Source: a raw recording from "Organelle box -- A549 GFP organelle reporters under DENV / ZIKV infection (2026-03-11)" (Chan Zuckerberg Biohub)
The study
Live A549 human lung adenocarcinoma cells, each well carrying one of six GFP-tagged organelle markers, are imaged every 6 h on a spinning-disk confocal in two uninfected wells, one dengue-infected well and one Zika-infected well. The collection allows organelle markers and cell appearance to be compared with and without virus.

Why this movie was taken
It is one uninfected control field (well A1) of 18 uninfected fields with this marker; there are also 9 dengue and 9 Zika fields. It was not chosen for what it shows and may be uneventful. Left panel: GFP-tagged MAP1LC3B, a marker for autophagosomes, as the archive's maximum projection, which may not span the cells' whole depth; shown at gamma 0.7 with fixed contrast, and the brightest parts can saturate. Right panel: label-free phase of the same field, one plane. There is no nuclear, membrane or infection channel. Scale 0.353 µm per pixel. Only 4 frames, at 0, 6, 12 and 18 h after the first frame, so cells can move, divide or detach unseen between frames. Bleaching, drift and focus are not corrected. Fields of one well may overlap and are not independent replicates.

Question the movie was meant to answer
Without virus, how do the MAP1LC3B signal and the number, shape and position of the cells compare across 18 h, as a baseline for the infected wells?

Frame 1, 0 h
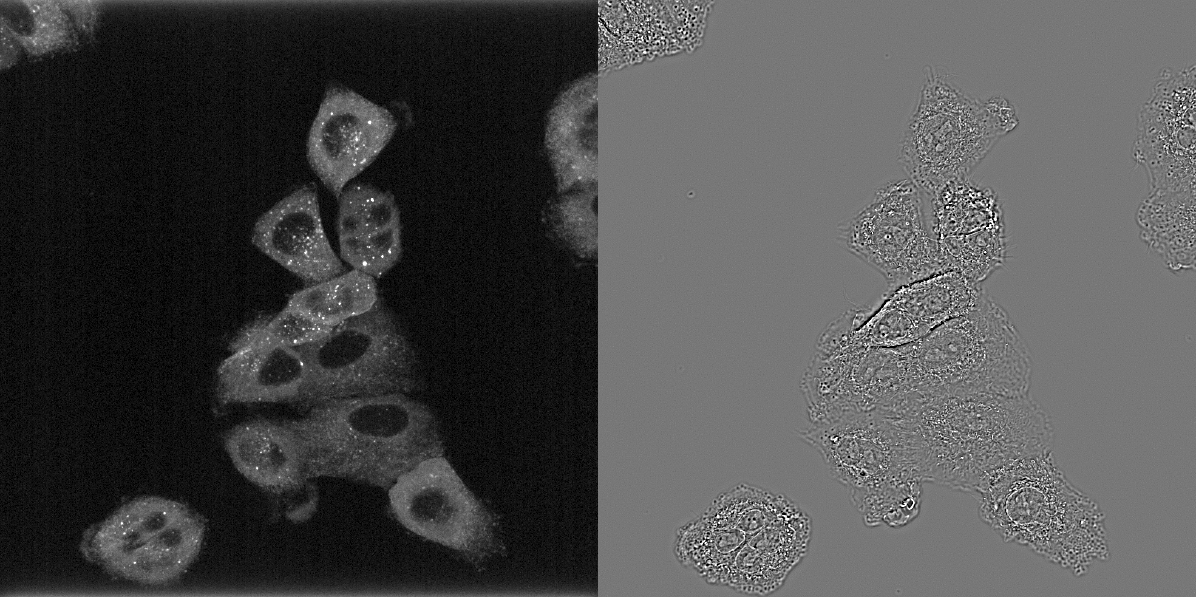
These A549 lung epithelial cells carry GFP-MAP1LC3B, which reports two pools of one protein. Soluble LC3 spreads through the cytoplasm. During autophagy, other work shows, LC3 is conjugated to phosphatidylethanolamine on forming autophagosomes, which enclose cytoplasm and damaged organelles, then fuse with lysosomes for recycling; these membranes appear as puncta. Dengue and Zika are known to remodel ER membranes and interact with autophagy, so this virus-free field sets the baseline for puncta, cell number and cell shape.

At the start, the cells look alive and attached, with about eleven forming a loose island, a tightly apposed pair lying apart and others cut by the field edges. Every cell has a diffuse LC3 pool that is weaker over the nucleus, and many also hold scattered puncta, consistent with basal autophagy. The load varies about tenfold: the compact cells of the upper island carry roughly 35 to 65 clear puncta per 1000 µm², the broadly spread cells 4 to 8. Thickness probably explains part of that difference, since compact cells stack more cytoplasm into the projection. A phase seam divides the isolated body into two cells, each with two nuclei or one lobed nucleus, and the compact body in the upper island is built the same way. A small rounded body beside the lower island sits on the rim of a thin cell sheet, so it is more likely a bleb or lifted edge than a free fragment. Puncta count alone cannot separate faster autophagosome formation from slower lysosomal clearance.

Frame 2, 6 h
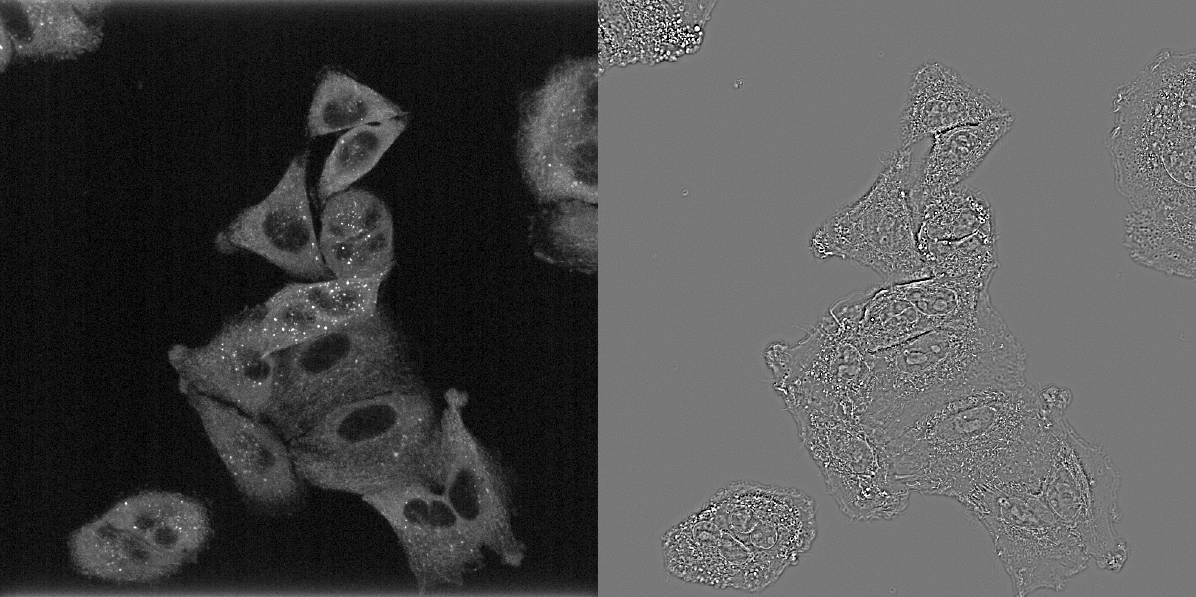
Cell division probably enlarged the island over these 6 h. Two smaller cells now occupy the place of the single top cell, and two sit where there was one at the lower tip, one of them with a bilobed or double nucleus. Mitosis itself fell between frames, but the empty surroundings make arrival of outside cells less likely.

The LC3 puncta shifted cell by cell rather than together. The likely top daughters together hold nearly as many puncta as their presumed parent (about 22 against 27), but only about 4 of the brightest class against 14, and the lower sister has more than the upper. The likely tip daughters went the other way, with about 18 puncta where their parent had 5. In other work, autophagosome synthesis stops at mitotic onset and resumes after division [PMC7138195], but these two families share no common outcome. The neighbouring triangular cell fell from about 33 puncta to 11 without dividing while its diffuse pool stayed level, so division is not required for a loss. Meanwhile the compact pair in mid-island gained bright puncta, and the broad cells stayed sparse. This suggests that basal autophagosome load varies over hours without virus, though focus could contribute.

The lower-left cell elongated, and the gap between the broad cells largely closed, indicating active spreading. The small rounded body is no longer distinct, perhaps drawn back into the cell edge.

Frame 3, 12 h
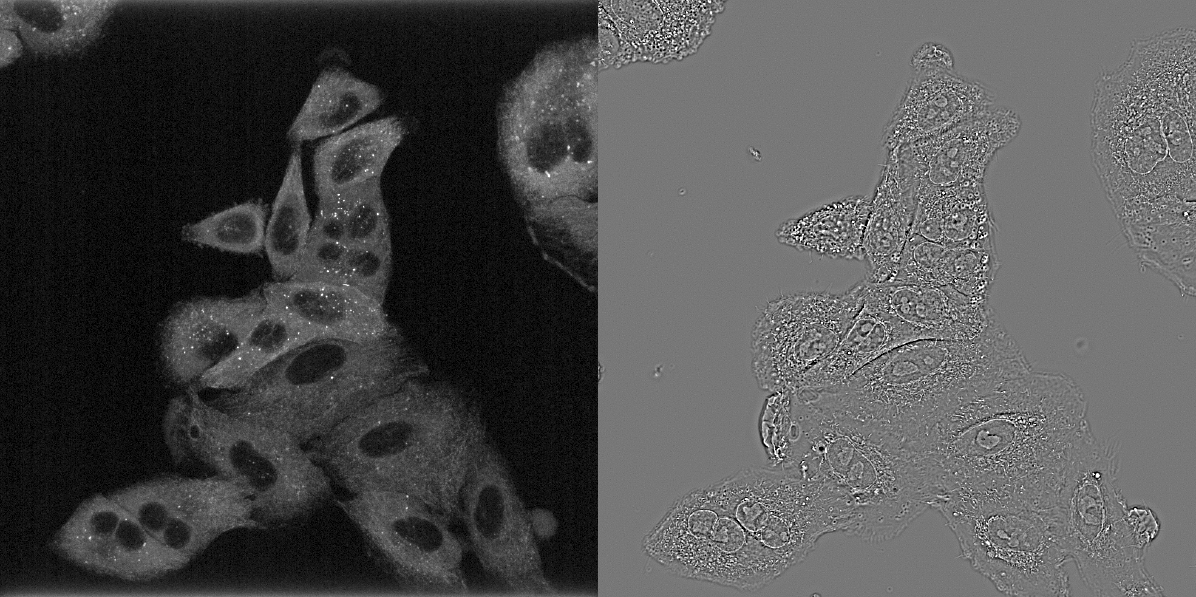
The island keeps growing and knitting together. The triangular cell near the top has probably divided: two smaller, single-nucleus cells now occupy its place, one tapering outward and one slim, again with mitosis unseen. One member of the isolated pair has spread a sheet that touches the lower-left cell, which itself broadened from a spindle into a flat sheet, so migration and spreading both contribute. The seam between the pair persists, with two clear nuclear profiles on each side, so these are two cells, each probably binucleate or with a lobed nucleus. Beside the lower-left cell, a phase-rough rim and a small vacuole-like ring without a nucleus suggest a lifted, ruffled edge rather than another cell.

LC3 puncta again changed locally. The mid-island pair lost many of its brightest spots (about 36 to 20) as it flattened, while its left neighbour holds fine puncta beside its nucleus. The spreading lower-left cell and isolated pair also show fewer. Lysosomal clearance or lower formation could explain the loss; thinning and focus could also contribute. The likely new daughters have a mostly even LC3 pool with about 1 and 7 puncta, but their parent was already sparse at about 11, so this does not show that division clears puncta.

The lower-tip nucleus that looked bilobed or double now appears as a single oval, favouring a transient lobed shape.

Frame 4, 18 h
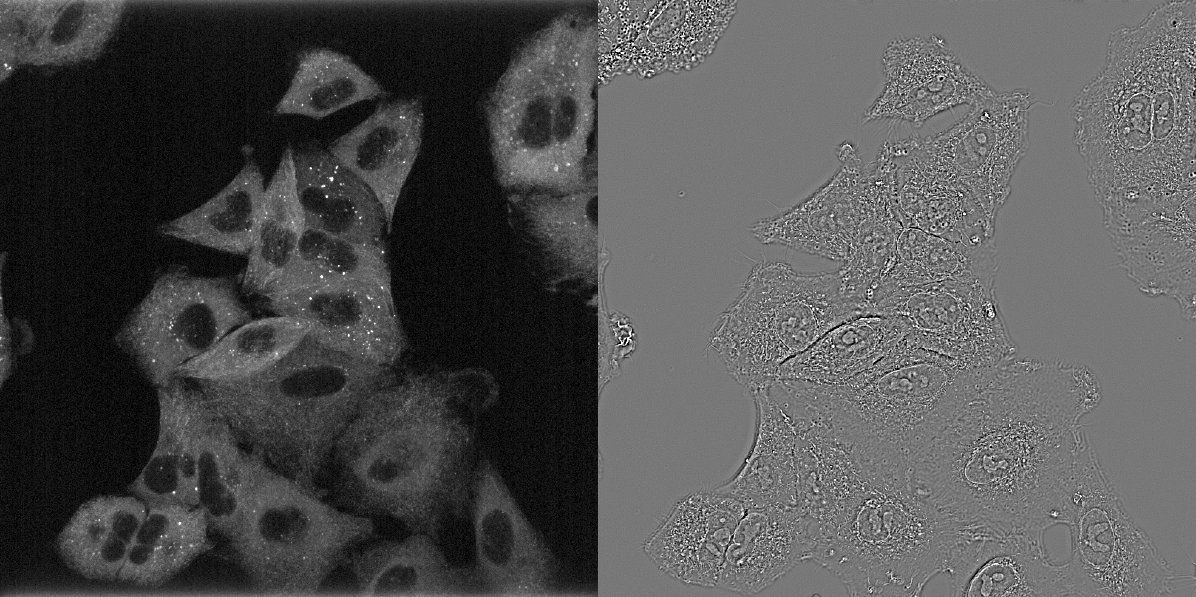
The island is loosening and rearranging rather than simply knitting together. The top cell has pulled away from the cell below it, leaving a gap and a narrow contact, while the lower cells have spread into a nearly continuous sheet with an oval opening near the tip. The formerly isolated pair has drawn in its spread sheet and become compact, still divided by its seam and with two nuclear profiles in each cell. Where the lower-left cell had one nucleus, there are now three main nuclear profiles and one small one, with a seam setting off the cell that holds a round nucleus and the small body. Division with uneven chromosome sharing could explain them, as could arrival of a neighbour; identities cannot be traced across 6 h. Another cell's edge has entered the field beyond the island, so migration does bring cells in.

LC3 puncta remain a property of individual cells. In the right-hand mid-island cell, they rose from about 18 to 30 and now gather on its outer side instead of mostly around the nucleus, perhaps through microtubule transport. Its spindle-shaped neighbour has fewer spots but a slightly stronger diffuse pool, which thickening could explain. The isolated pair regained puncta (about 11 to 17), whereas broad cells stayed sparse. Across the field, puncta per cell area did not change over these 6 h, so the local gains and losses balance.

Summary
These uninfected A549 cells maintain a soluble cytoplasmic LC3 pool plus puncta that probably mark basal autophagosomes. Puncta number depends on both formation and lysosomal clearance. At 0 h, about eleven cells formed a loose island, with a tightly apposed pair apart; compact cells held more and brighter puncta than broad ones. By 6 h, the top cell and lower-tip cell had each probably become two, and by 12 h so had the triangular upper cell, although no mitosis was caught. The isolated pair met the island by 12 h and compacted again by 18 h, when extra nuclei lay beside it. Lower cells spread into a nearly continuous sheet, while the top cell largely separated from its neighbour by 18 h.

LC3 changed cell by cell. The triangular cell lost most puncta by 6 h while the likely tip daughters gained them, and the mid-island pair gained bright puncta at 6 h but lost many by 12 h. Some right-hand cells still held bright puncta at 18 h.

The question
The movie answers partly. The island and isolated pair went from about 13 cells at 0 h to 15, 16 and about 18 at 18 h, the last count being the least certain. Growth is likely, but migration and misread cell boundaries also contribute. Shapes ranged from compact to spindle to broad and flat, and contacts both formed (12 h) and loosened (18 h). Cell-covered area nearly doubled, from about 20% to 39% of the field. The diffuse LC3 level stayed within about 7%, which argues against strong bleaching. Clear puncta stayed near 200 in all (187 to 220), so their density fell from about 22 to 14 per 1000 µm², mostly by 12 h. Much of this is the same number of puncta in more, flatter cytoplasm; thinner cells and focus could add to it. Three other uninfected fields measured the same way ranged from no clear change to a fall of about 30%. Infected wells should therefore be compared at matched time and cell spreading. Four fields, some from one well, only begin to give the baseline's spread, and puncta do not measure autophagic flux.

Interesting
1. Several cells show paired or lobed nuclei. The compact right-hand upper body and the isolated body are each two cells divided by a seam, with two nuclear profiles per cell from 0 h onward; the right-edge cell shows two from 12 h. Closely packed cells alone therefore do not explain them, but failed cytokinesis and nuclear lobing both could. The profiles are clear, but the cause is uncertain. Nuclear and membrane markers imaged every 5–10 min would separate these.

2. Likely sister cells do not clearly share a puncta load. At 6 h the two top daughters hold about 6 and 16 puncta and the tip daughters 13 and 5; at 12 h the triangular cell's daughters hold 1 and 7. Sisters may divide autophagosomes unevenly or diverge soon after mitosis. Confidence is low, with three inferred families. Lineage tracking with tandem mCherry-GFP-LC3 and bafilomycin could test sibling similarity and flux.

3. LC3 is strongly reduced over nuclei in every frame. In the flat cells, the signal there is only about 8–24% of the surrounding cytoplasm after background subtraction, so exclusion is likely real despite the projection. This differs from transiently transfected COS-7 cells, where soluble EGFP-LC3 was enriched about 1.8-fold in the nucleus and inducing autophagy changed its nuclear share only modestly [PMC2843706]. Cell type, tag design or expression level could account for the difference. Confocal stacks, endogenous LC3 staining and a fed-versus-starved comparison would test it.

